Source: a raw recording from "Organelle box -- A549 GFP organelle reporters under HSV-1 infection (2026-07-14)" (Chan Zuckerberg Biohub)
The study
Live A549 human lung adenocarcinoma cells, each well carrying one GFP-tagged organelle marker, are left uninfected or given mCherry-tagged herpes simplex virus 1 (HSV-1) at MOI 3 and imaged by spinning-disk confocal.

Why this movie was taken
It is one field of many in a systematic collection (for this marker, 32 infected and 18 uninfected fields), not chosen for what it shows; it may be uneventful. This is infected well D3. Top left: GFP, labelled ATG101 (autophagosome formation sites), but the name is doubtful: the pattern matches EDC4 (P-bodies) on other plates, so lines may have been swapped. Top right: label-free phase, one plane. Bottom left: viral mCherry, which fills infected cells, one plane. Bottom right: Hoechst (DNA), one plane. GFP is a maximum projection that may not span the whole cell depth. Six frames, at 0, 3, 6, 9, 12 and 15 h after virus addition; cells can move, divide or detach unseen between them. 0.351 µm per pixel. Fluorescence is reduced in size, with fixed contrast and gamma 0.7; the brightest parts can saturate. No bleaching, drift or focus correction was added.

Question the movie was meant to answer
Do the GFP pattern, cell shape, nuclear DNA and viral mCherry signal change over 15 h after virus addition, and if so when and in which cells?

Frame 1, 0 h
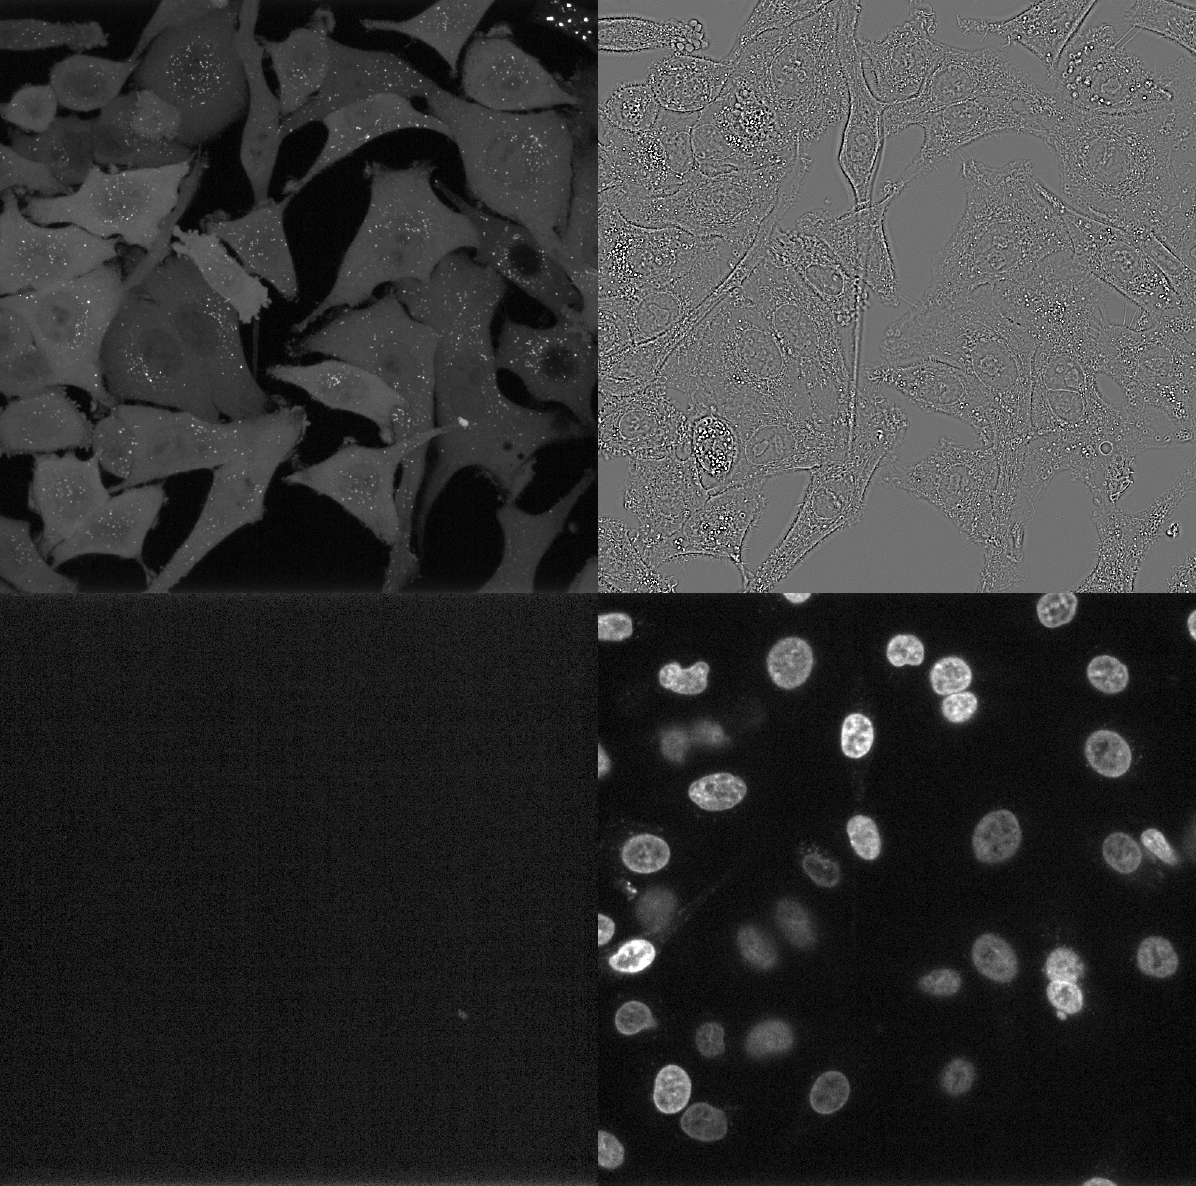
These A549 lung carcinoma cells are at the start of HSV-1 exposure. In other work, HSV-1 fuses with the cell, sends its capsid to a nuclear pore and copies its DNA in the nucleus, pushing host chromatin aside. The viral Vhs protein degrades mRNA, and ICP34.5 can restrain autophagy through Beclin 1, to a degree that depends on cell type [PMC9655901]. The GFP marker could therefore report either of two processes. ATG101, part of the ULK1 complex, would mark sites where autophagosomes begin; EDC4, a decapping scaffold, would mark P-bodies, where untranslated mRNA and decay factors gather. Most cells hold a diffuse cytoplasmic pool with many discrete puncta. So many puncta without imposed starvation fit P-bodies somewhat better, but do not settle the identity.

The cells still look uninfected. Most are spread and attached, with protrusions and open gaps between them, and expression of the marker varies from cell to cell. Their nuclei have textured chromatin and dark nucleoli, with no clear margination. A cell with two touching nuclei and a few lobed nuclei probably reflect the irregular divisions of this cancer line; two more nuclei share one large flat expanse that may be a binucleate cell or two overlapping cells. One compact, granular cell may already be stressed. No cell shows mCherry, as expected before viral genes are expressed; the lone speck coincides with a very bright GFP body, so it is probably autofluorescent debris or bleed-through.

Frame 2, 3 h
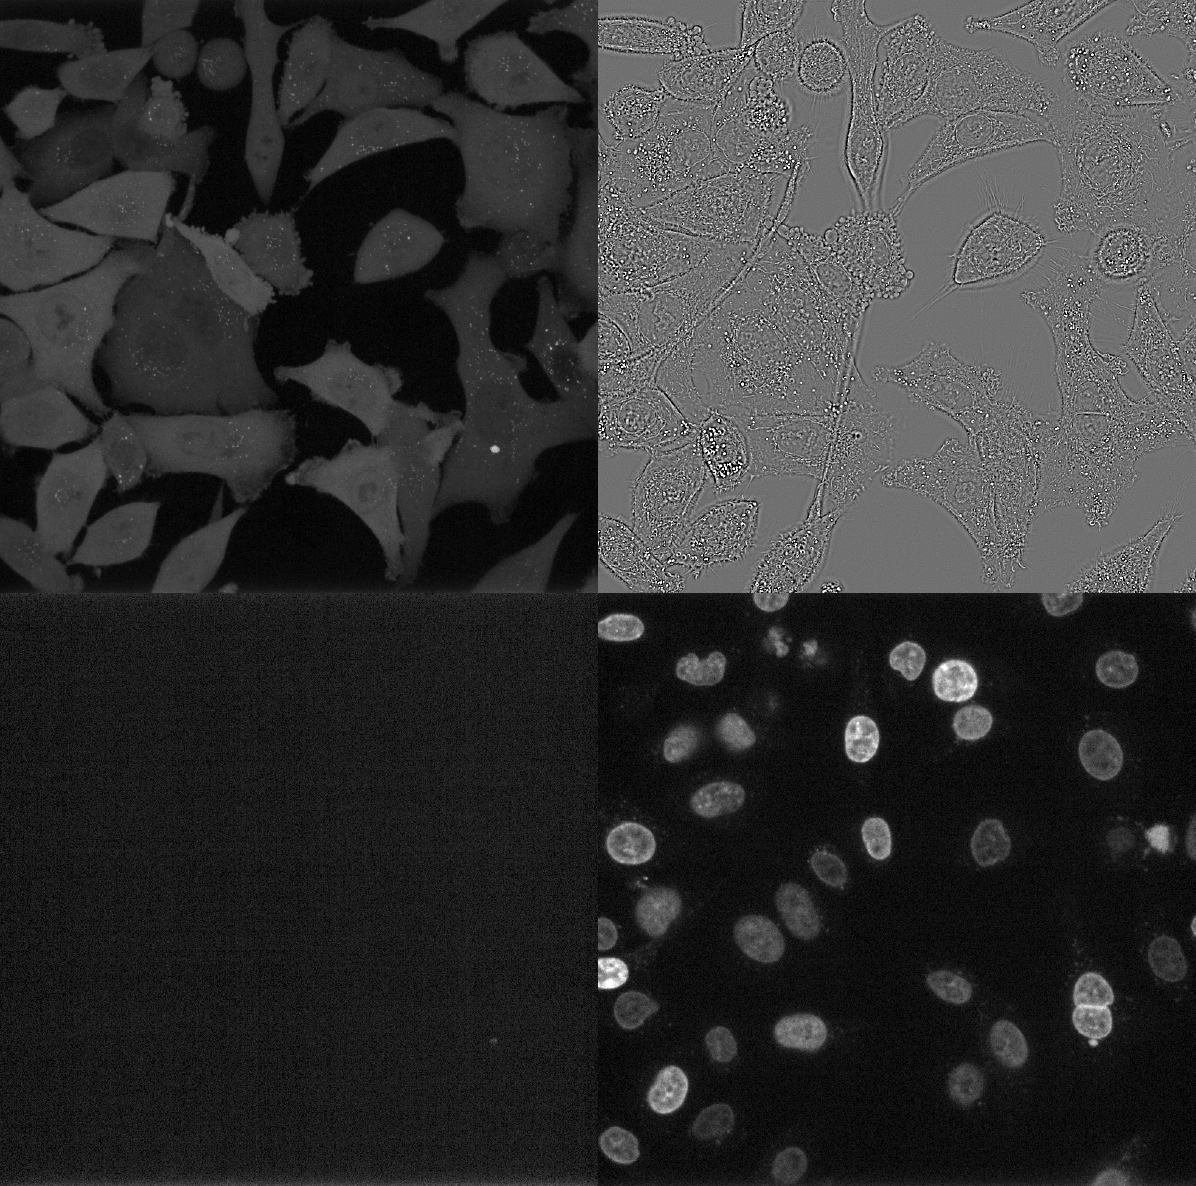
The cells have lost many of their GFP puncta before any viral gene expression is detectable, but this is not an effect of the virus. Bright foci fall by about half per unit of cell area, and the diffuse cytoplasmic pool dims; uninfected fields lose at least as large a share of their foci over the same 3 h. Recovery from handling, or the first exposure to imaging, is therefore a better explanation than mRNA decay driven by incoming Vhs. A few cells, including the large expanse with two nuclei, keep some foci.

Cell shape does begin to part from the controls. Infected-well cells cover less of the field than at 0 h, while uninfected cells spread a little further. One spread cell has pulled into a compact lens with retraction fibres, another has rounded at the right, and another now blebs around its margin. Near the top, a large cell has been replaced by two round cells with paired, condensed DNA clumps, probably late mitosis. A compact DNA clump at the right lies where a small, very bright nucleus already lay at 0 h, so a dying cell is more likely than mitosis.

Host chromatin is not yet displaced: some nuclei look smoother because they have come into focus, but their centres remain as filled as at 0 h. No cell shows mCherry; the speck moved with its GFP body, supporting an artefact.

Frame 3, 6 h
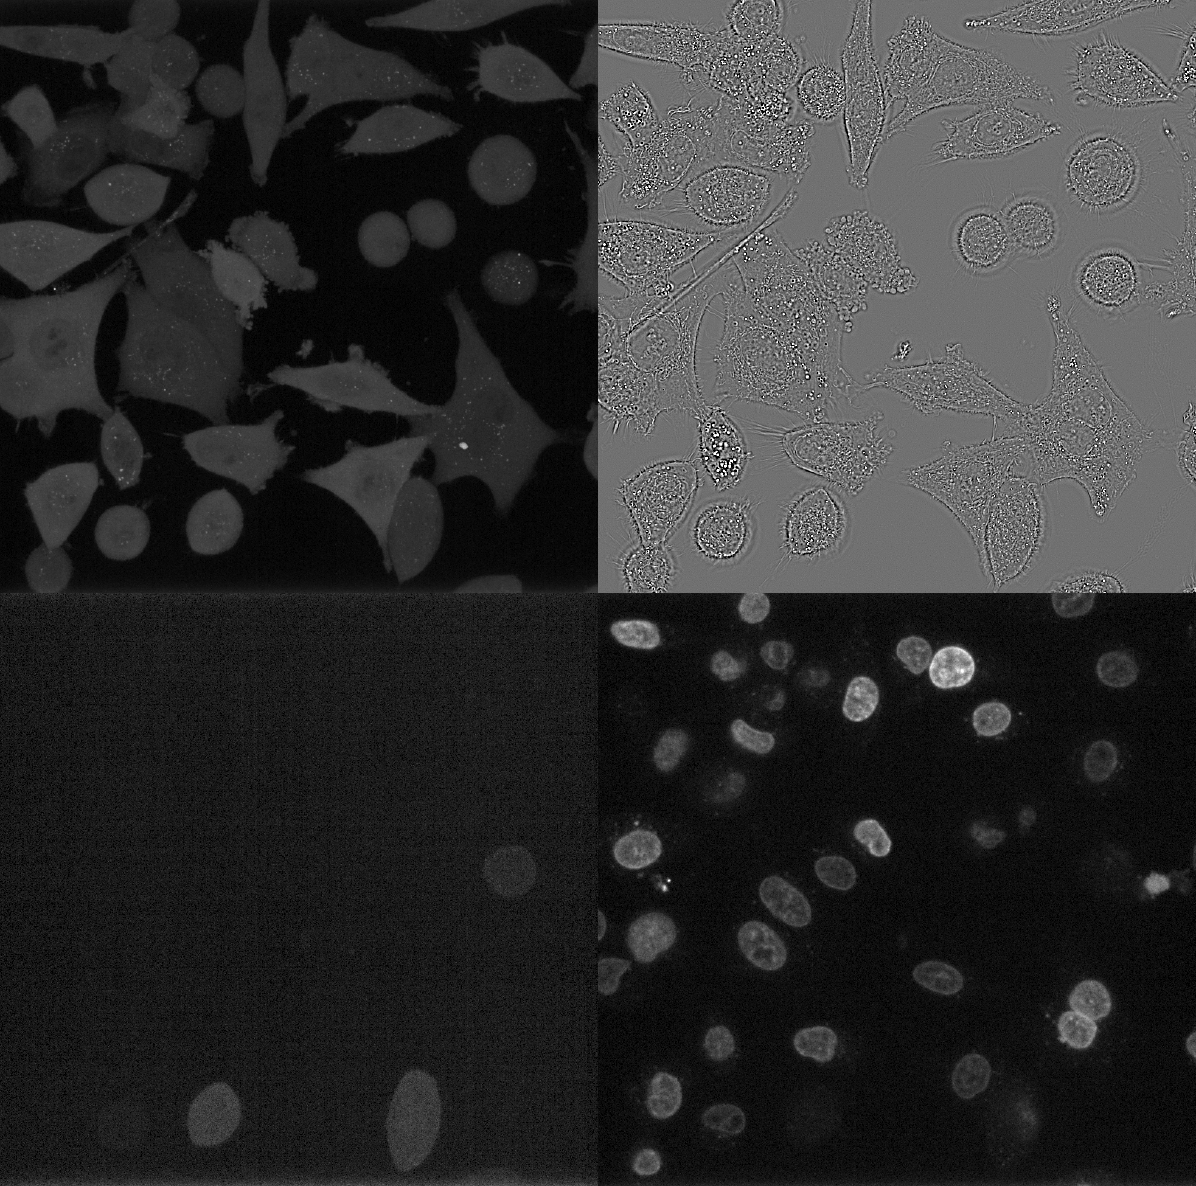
Viral gene expression is now detectable in a few cells. mCherry fills three rounded or oval cells and, very faintly, a fourth, all at least partly retracted. Retraction runs ahead of the reporter: cells now cover about half the field, down from three quarters at 0 h, although only these few express mCherry, and a large, previously spread cell has rounded around a single interphase nucleus without visible signal. Uninfected cells keep spreading over the same hours, so this is probably an early effect of virus exposure on actin and adhesion rather than handling stress. The retracted lens-shaped cell has been replaced by two touching round cells with separate, faint nuclei, probably daughters.

GFP puncta do not track infection neatly. Two mCherry-positive cells look mostly smooth, but another retains several, so viral expression has not uniformly cleared the foci.

Nuclear DNA in several mCherry-positive cells is faint or blurred, probably lifted from focus by rounding; nuclei that are in focus remain filled and textured. The large expanse with two nuclei now shows a border between them, so it is two overlapping cells rather than one binucleate cell. The compact DNA clump persists beside a round infected cell, favouring a dead remnant over mitosis.

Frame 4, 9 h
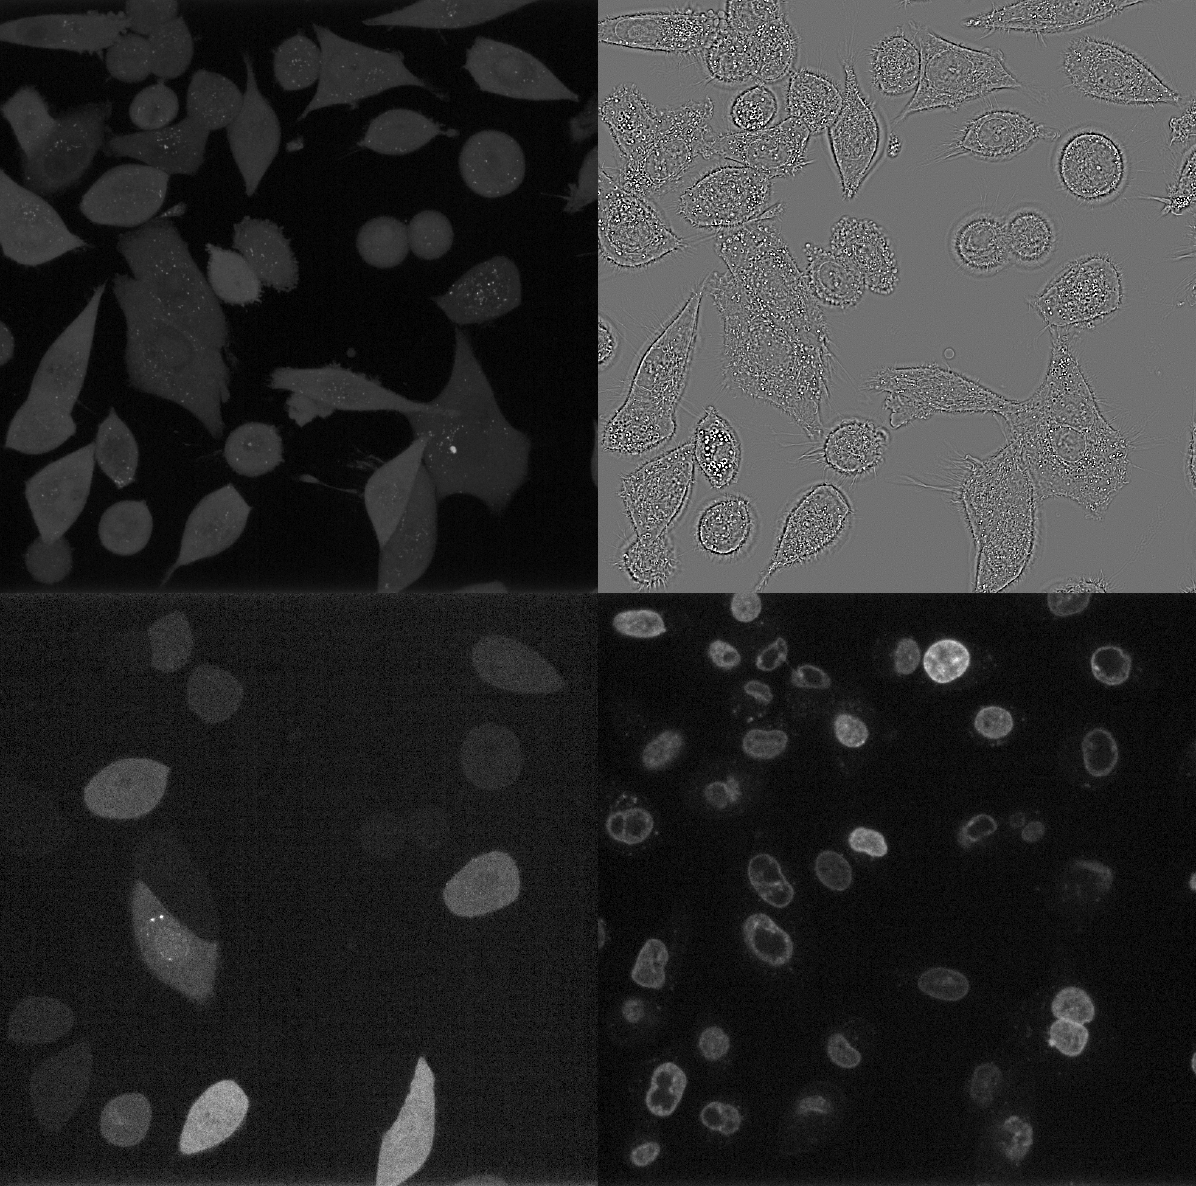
Viral gene expression has spread to about seventeen cells, many only just positive, and nuclei are being reorganised. The earliest mCherry-positive cells near the bottom have brightened strongly, while the two touching round cells are among the faintest, so infection is advancing asynchronously. Several newly positive cells have lost their textured chromatin; Hoechst now outlines a thin rim around a dark interior, sometimes divided by strands. Roughly a third of nuclei now have dark centres, against few or none in uninfected fields. In other work, growing replication compartments push host chromatin to the nuclear edge in this way [PMC6832731], which is probably what happens here. Most clearly mCherry-negative nuclei, including the touching pair in a large spread cell, stay filled and textured, which favours infection over focus.

The large round cell that lacked mCherry at 6 h is now faintly positive with a rimmed nucleus, supporting early infection as the cause of its rounding. Rounding is partly reversible: some early-positive cells have become angular or tailed. A newly rounded cell still lacks mCherry.

Infected cells still have separate contents: of the two overlapping flat cells, one is brighter with small mCherry dots at its nucleus and the other only faint, with a sharp border between them. GFP puncta still do not follow viral load; one bright mCherry cell holds more foci than before, whereas others remain smooth.

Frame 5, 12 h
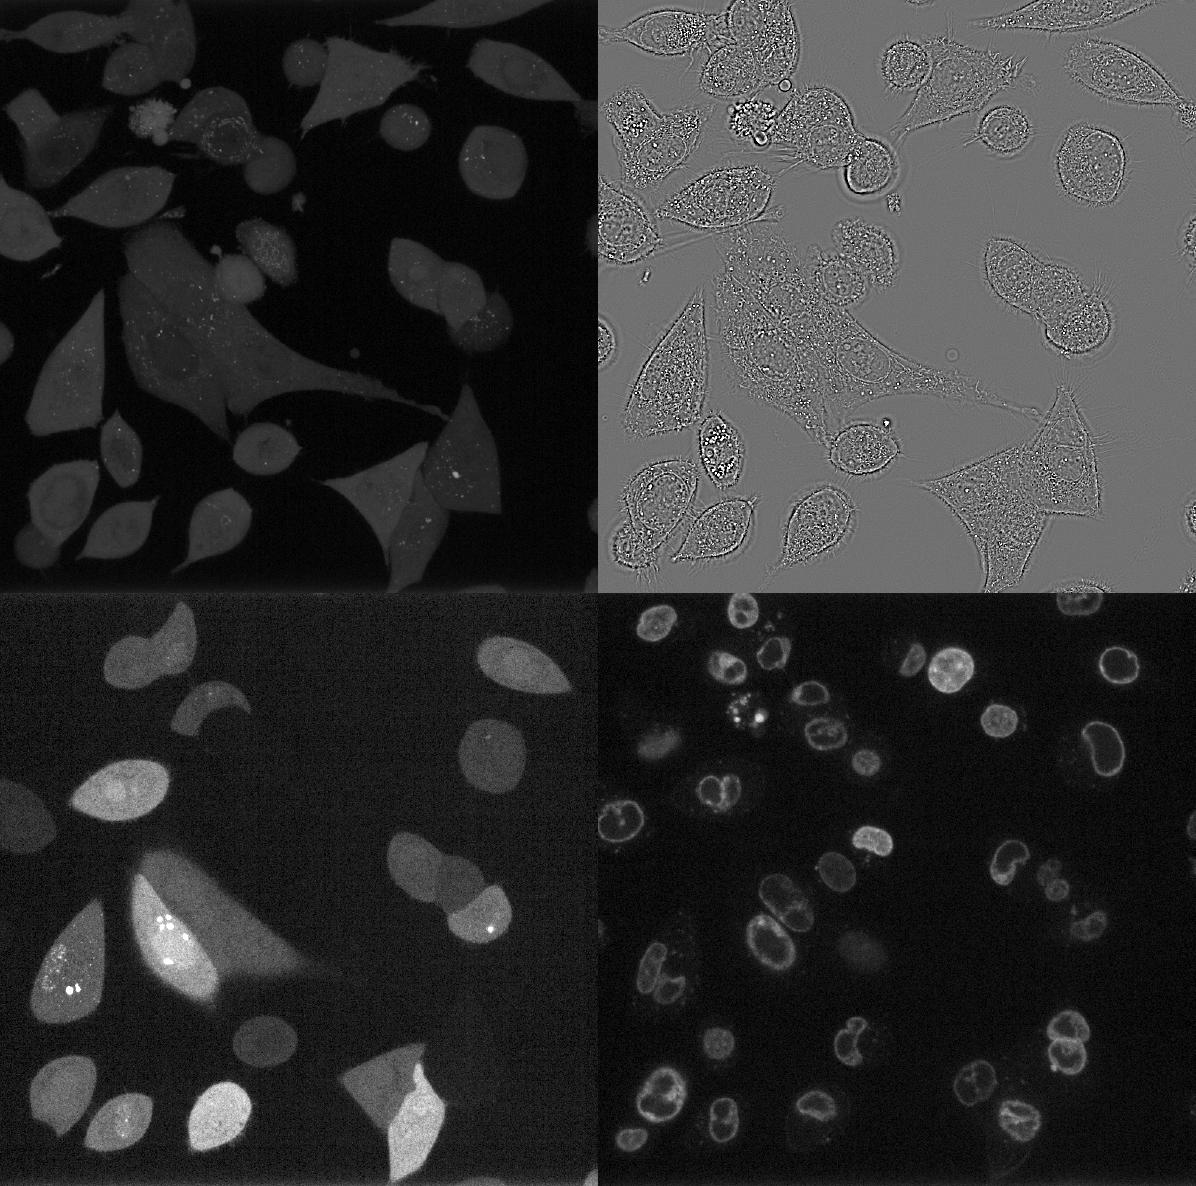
Infection has moved into a stronger expression phase, and some infected cells appear to have fused with neighbours. Nearly all cells positive at 9 h have brightened, and several more, including a retracted cell that was round and negative at 9 h, now show mCherry. At the left, a positive cell and the negative cell it touched at 9 h have become one outline holding two nuclei and an even mCherry level. In the centre, mCherry is likewise even across a faintly positive spread cell and an elongated neighbour that was negative and richer in GFP; their GFP levels have also evened out. Mixing of both proteins suggests fusion, which HSV-1 glycoproteins gB, gD and gH/gL can drive [PMC10892784], though overlap is possible. Other touching cells keep sharp mCherry borders, so fusion is not general.

In the brightest spread cell, small mCherry dots have become large bodies within the nuclear outline, and the left two-nucleus cell has bodies and fine grains. These may be viral assembly sites or aggregates of the tagged product. Host chromatin is displaced further: two mCherry-positive cells toward the upper right have almost hollow nuclei.

A small round cell near the top has died, its DNA broken into bright clumps and its surface blebbed, suggesting apoptosis; without mCherry, infection is unproven. GFP has changed form in two mCherry-negative cells: beside the dead cell, short curved threads ring a nucleus whose chromatin already forms a rim, and a blebbed cell holds a mesh of similar threads. Three uninfected fields show only puncta, so this probably reflects virus exposure, but the structure is unknown.

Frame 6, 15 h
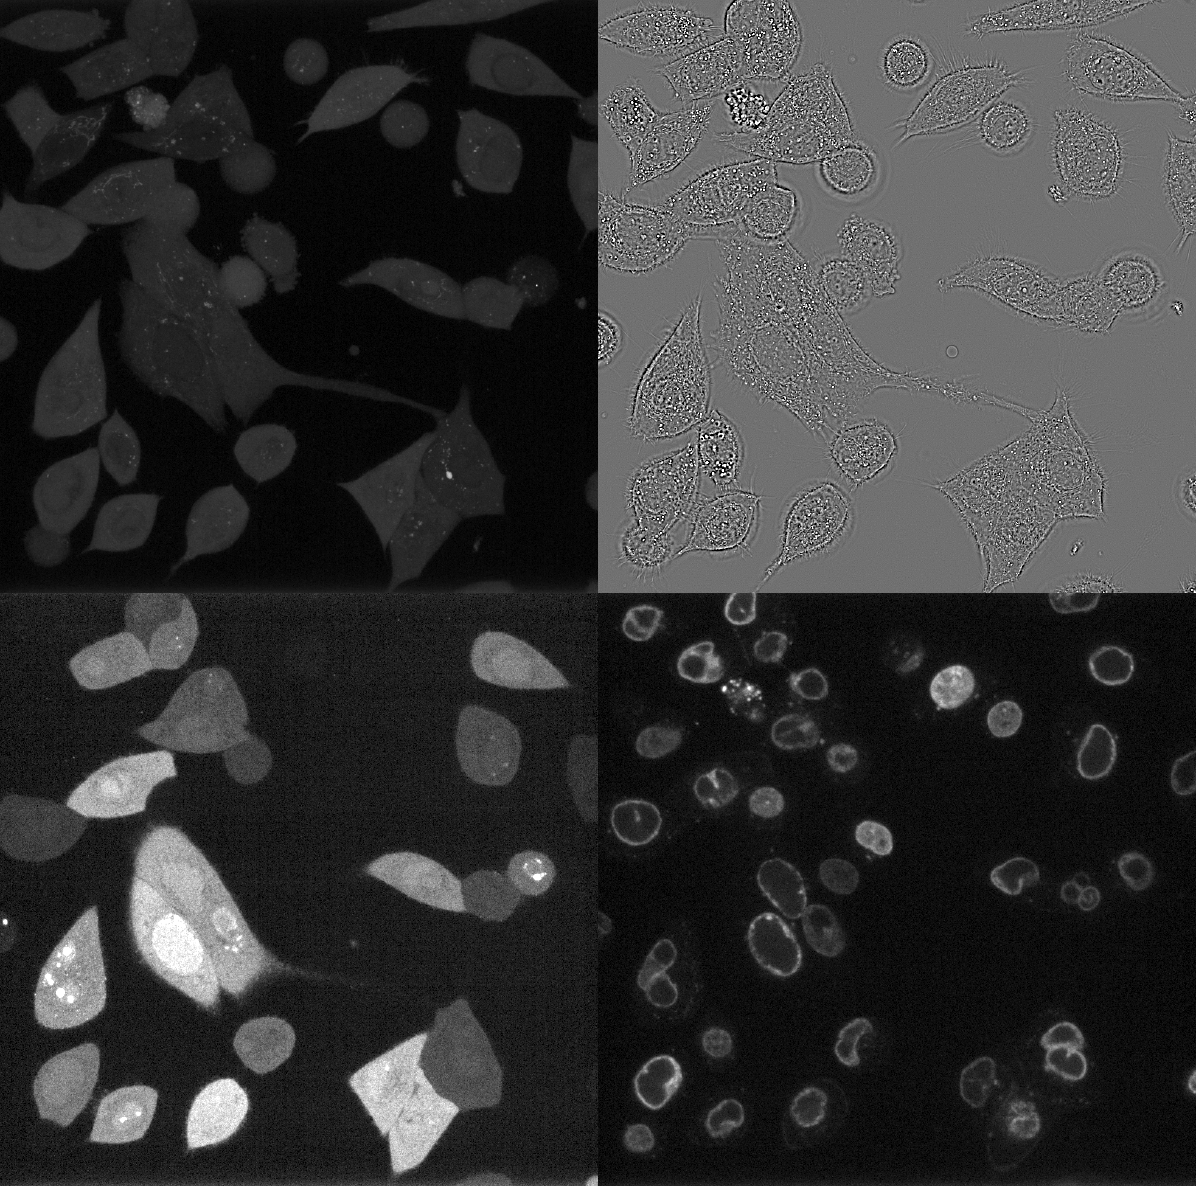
The infected cells are moving deeper into infection, and the tagged viral product now concentrates in some nuclei. The apparently fused cell in the centre has brightened sharply and evenly, with both nuclei standing out. In its bright neighbour, which keeps a sharp border, a strong nuclear signal bounded by a thin Hoechst rim now fills the area where separate mCherry bodies lay. This suggests nuclear import or viral assembly, but the signal is near saturation, so bodies could persist unseen within it. Other cells have gained bodies.

A third pair may have fused near the top: the negative cell with the GFP ring and its crescent-shaped infected neighbour now share one outline, two rimmed nuclei and an even mCherry level. A faint GFP step remains between them, so separate onset in the second cell is also possible.

The spread cell at the lower right, barely above background at 12 h, is now clearly positive with strongly rimmed nuclei. A dim cell at the left edge also has an almost hollow nucleus, whereas several negative cells keep filled nuclei.

Shape still varies: one infected cell has elongated while a bright cell nearby has rounded. GFP threads remain uncoupled from mCherry: the perinuclear ring has given way to larger spots in the newly positive cell, and the mesh has faded in the blebbed cell, yet a negative cell on the left has gained a branching network and an infected cell has threads arching over its nucleus. The threads do not identify the marker.

